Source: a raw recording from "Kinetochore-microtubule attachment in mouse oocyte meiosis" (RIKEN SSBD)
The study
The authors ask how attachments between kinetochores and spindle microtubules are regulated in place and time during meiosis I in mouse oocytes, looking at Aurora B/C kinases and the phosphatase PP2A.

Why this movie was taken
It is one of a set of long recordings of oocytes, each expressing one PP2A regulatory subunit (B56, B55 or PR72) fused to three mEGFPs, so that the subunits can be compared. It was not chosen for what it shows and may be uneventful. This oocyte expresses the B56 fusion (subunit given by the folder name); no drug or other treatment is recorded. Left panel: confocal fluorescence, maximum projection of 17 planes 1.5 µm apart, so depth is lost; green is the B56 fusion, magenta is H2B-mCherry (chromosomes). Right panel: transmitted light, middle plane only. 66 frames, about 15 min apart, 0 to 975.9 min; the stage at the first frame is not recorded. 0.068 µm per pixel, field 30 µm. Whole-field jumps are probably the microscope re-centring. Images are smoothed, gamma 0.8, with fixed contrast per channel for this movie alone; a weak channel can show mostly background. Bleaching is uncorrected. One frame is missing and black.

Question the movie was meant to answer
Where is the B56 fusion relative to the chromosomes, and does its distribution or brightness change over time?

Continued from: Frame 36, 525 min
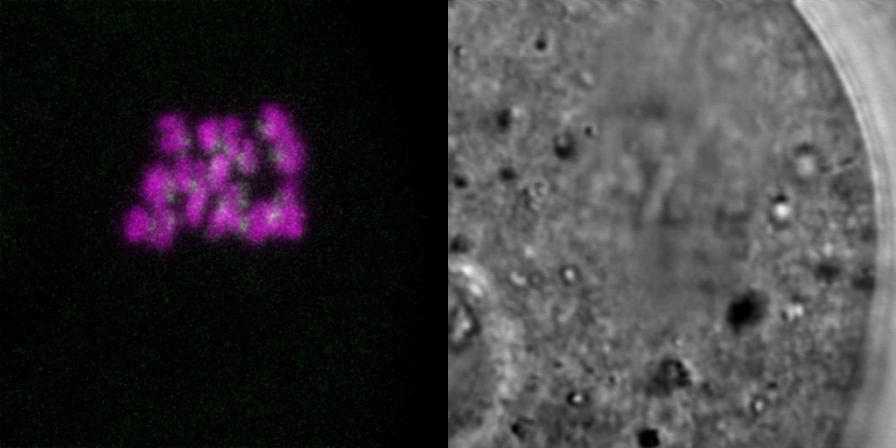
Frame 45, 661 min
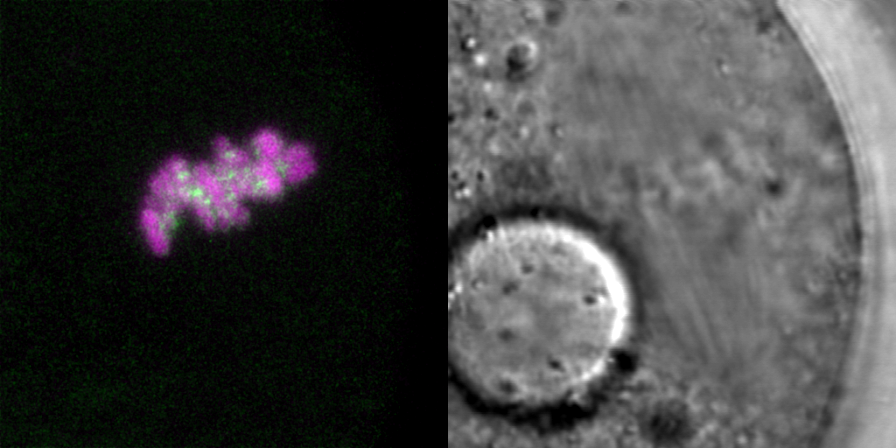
The oocyte is aligning its chromosomes on a spindle, most likely in meiosis II. The set stays scattered until about 571 min, draws together by 601–616 min, then forms a ragged band by 631 min with one chromosome still outside it. By 661 min the band is about 13 µm long and 4–5 µm thick, compared with 12 by 9 µm at 525 min. Fine streaks in the granule-poor zone run roughly across it, as microtubules would across a metaphase plate, so congression is probable. Part of the narrowing could come from the spindle tilting edge-on. One bent end shows alignment is incomplete.

B56 foci persist between or beside paired lobes, and the outlying chromosome at 631 min carries a distinct one. At 661 min several brighter foci lie within the band, fitting sister centromeres or kinetochores. Total B56 on the chromosomes has doubled since 525 min, mostly from about 556 min onward. Closer packing cannot explain this, because overlap in a maximum projection hides signal rather than adding it, and the H2B-mCherry total falls slightly over the same time. Recruitment has therefore probably risen as the chromosomes align, though continued expression could feed it. The cytoplasmic pool stays dim.

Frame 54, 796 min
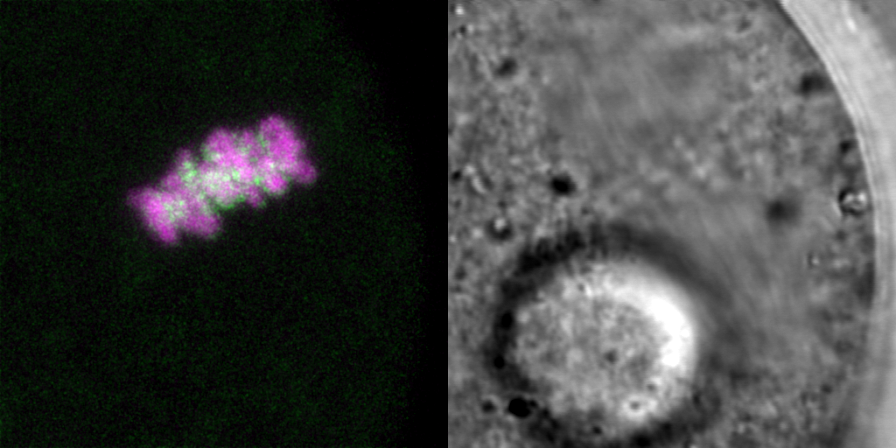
The oocyte has straightened its chromosomes into a metaphase plate and holds it, very probably in metaphase II. By 691 min the bent end has drawn in, and the band stays about 12–14 µm long and mostly 4–5 µm thick through 796 min. This persistence makes a passing spindle tilt a weaker explanation for the earlier narrowing. Streaks on both sides still run roughly across the plate, as spindle microtubules would. Alignment is dynamic: one chromosome stands off one end at 721 min, is back against the plate by 751 min, and is within it by 781 min. No sister sets separate. Mouse eggs are known to arrest here through Emi2 inhibition of APC/C, which would fit, but two hours cannot establish arrest.

B56 foci persist, mainly along the plate's middle, with chromosome arms projecting outward. This strengthens the reading of paired sister centromeres or kinetochores in telocentric chromosomes. Individual foci flicker between frames, but the plate's total B56 creeps up by more than a third from 661 to 796 min, partly because slightly more chromatin is in view. B56 enrichment thus outlasts alignment, over a cytoplasmic pool that stays dim.

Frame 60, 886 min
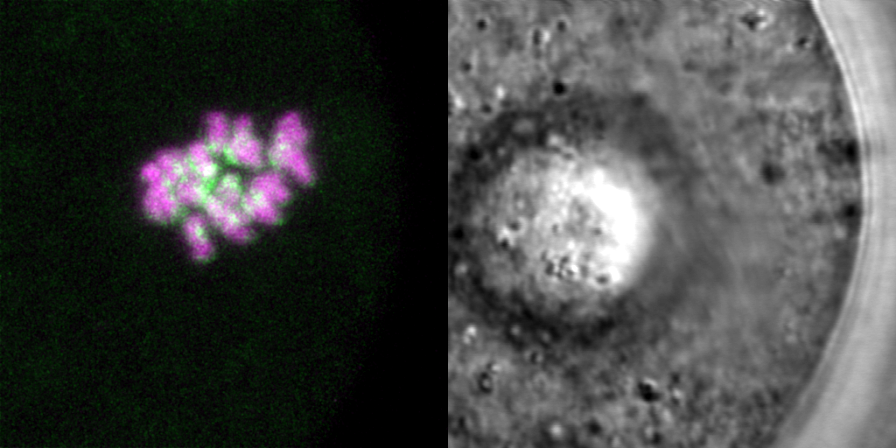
The oocyte's metaphase plate is probably turning toward face-on view rather than coming apart. The chromosomes keep a narrow band through 826 min, although its two halves look slightly offset, then widen it between 841 and 856 min. By 886 min they form a rosette about 12 by 8–9 µm, with a small chromosome-free centre and arms pointing outward. The spindle streaks fade and the droplet shifts several micrometres relative to the chromosomes, so the spindle, cytoplasm or whole oocyte may have rotated. Partial loss of alignment remains possible, especially for the rod at the lower edge, but no two sister sets move apart, so anaphase II is not supported. Orientation may thus have contributed more to the earlier narrowing than my last note suggested.

B56 foci now line the central gap and the inner parts of chromosomes, fitting inward-facing centromeres or kinetochores of telocentric chromosomes. They are easier to see, but less overlap could explain this; the cytoplasmic pool stays dim.

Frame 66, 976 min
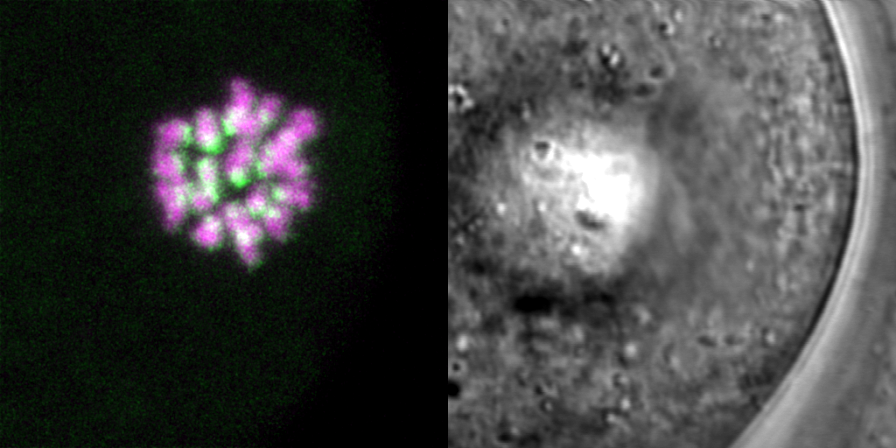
The oocyte holds its chromosomes in a metaphase plate, very probably of meiosis II, now seen nearly face-on. The elongated rosette rounds out by about 916 min, then stays a disc about 11 by 12–13 µm to the end. Its diameter matches the length of the earlier edge-on band, supporting plate rotation over loss of alignment, although the projection cannot show whether every chromosome lies in one plane. The rod at the lower edge becomes part of the rim by 916 min. Small gaps open and shift between chromosomes, so they still jostle, but no sister sets separate; this fits the known metaphase II arrest.

B56 foci sit at the inward ends of many rim chromosomes and between interior ones, as expected if centromeres face inward and arms radiate outward. Some look sharper at 961–976 min, but better spacing could explain that. The cytoplasmic pool stays dim. B56 thus remains concentrated near probable centromeres or kinetochores, possibly held by shugoshin or BubR1, hours after alignment.

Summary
The oocyte very probably completed meiosis I and reached a metaphase II plate. It began with an intact germinal vesicle and a nucleolus wrapped in chromatin (0 min). The vesicle was gone by 15 min, and compact bivalents had spread around the forming spindle by 60 min. They shuffled while gaining a shared orientation, clear from 135 min, and drew into a belt-like array by 165 min, probably through motors and lateral microtubule contacts. At 255–345 min several stretched to 5–6 µm, as expected when homologous kinetochores are pulled apart against chiasmata. They had gathered into no tight plate by 375 min.

Homologue separation was not seen directly, but it probably began by 390 min: total H2B-mCherry halved, short ovals replaced the rods, and one dense ring was present by 405 min. A probable polar-body mass appeared at 465 min. The retained chromosomes scattered, gathered into a band by 661 min and held a plate that turned face-on after 841 min. No sister separation occurred by 976 min, fitting the known metaphase II arrest.

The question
The movie answers this partly. B56 is excluded from the nucleus at 0 min and diffuse until about 90 min. A few spots appear on bivalents at 105–135 min, and 20 or more foci at 150–165 min. At 180–375 min foci lie at or just beyond bivalent tips, fitting kinetochores or centromeres. Their number rises to 50–60, and total B56 on chromosomes grows about tenfold from 180 to 345 min while the cytoplasmic pool does not rise. It falls sharply at 390 min and is undetectable at 405–435 min. B56 then marks a probable midbody at 450–480 min, returns to chromosomes between paired lobes, and doubles from 525 to 661 min as the plate forms.

The meiosis I rise fits the timed build-up of PP2A-B56 proposed to overcome Aurora B/C at kinetochores in mouse oocytes [PMC7072534]. The later increase after 841 min is mostly explained by less overlap in the face-on plate. Continued expression, depth and bleaching prevent an absolute measure of recruitment, and without a kinetochore marker the exact site is unresolved. Two other oocytes with this fusion show the midbody-like patch but weaker or no foci, so foci may depend on expression level or background.

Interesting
First, B56 may shift from outward-facing kinetochores in meiosis I to the region between sister centromeres in meiosis II, with a gap at anaphase. That could mean a change from BubR1 to shugoshin recruitment. Confidence is low to moderate, because geometry changes too. Three-dimensional imaging with CENP-C, BubR1 and SGO2, plus removal of each recruiter, would test it.

Second, bivalents shared an orientation about four hours before anaphase and never formed a visible tight plate in meiosis I. Orientation may precede centring, or extra B56 may stabilise uneven attachments. I am fairly sure of the order, but not the cause. Labelled microtubules, cold-stable attachment assays and oocytes with lower or no B56 fusion would help, with shorter intervals around 375–420 min.

Third, the bivalent array turned by about 100° between 150 and 270 min and then partly back, with the droplet moving the same way at 180–225 min. This suggests rotation of the cytoplasm or whole oocyte. Confidence is moderate for shared movement, low for mechanism. Tracking the cortex and zona, with and without actin inhibition, would separate cytoplasmic flow from whole-cell rotation.

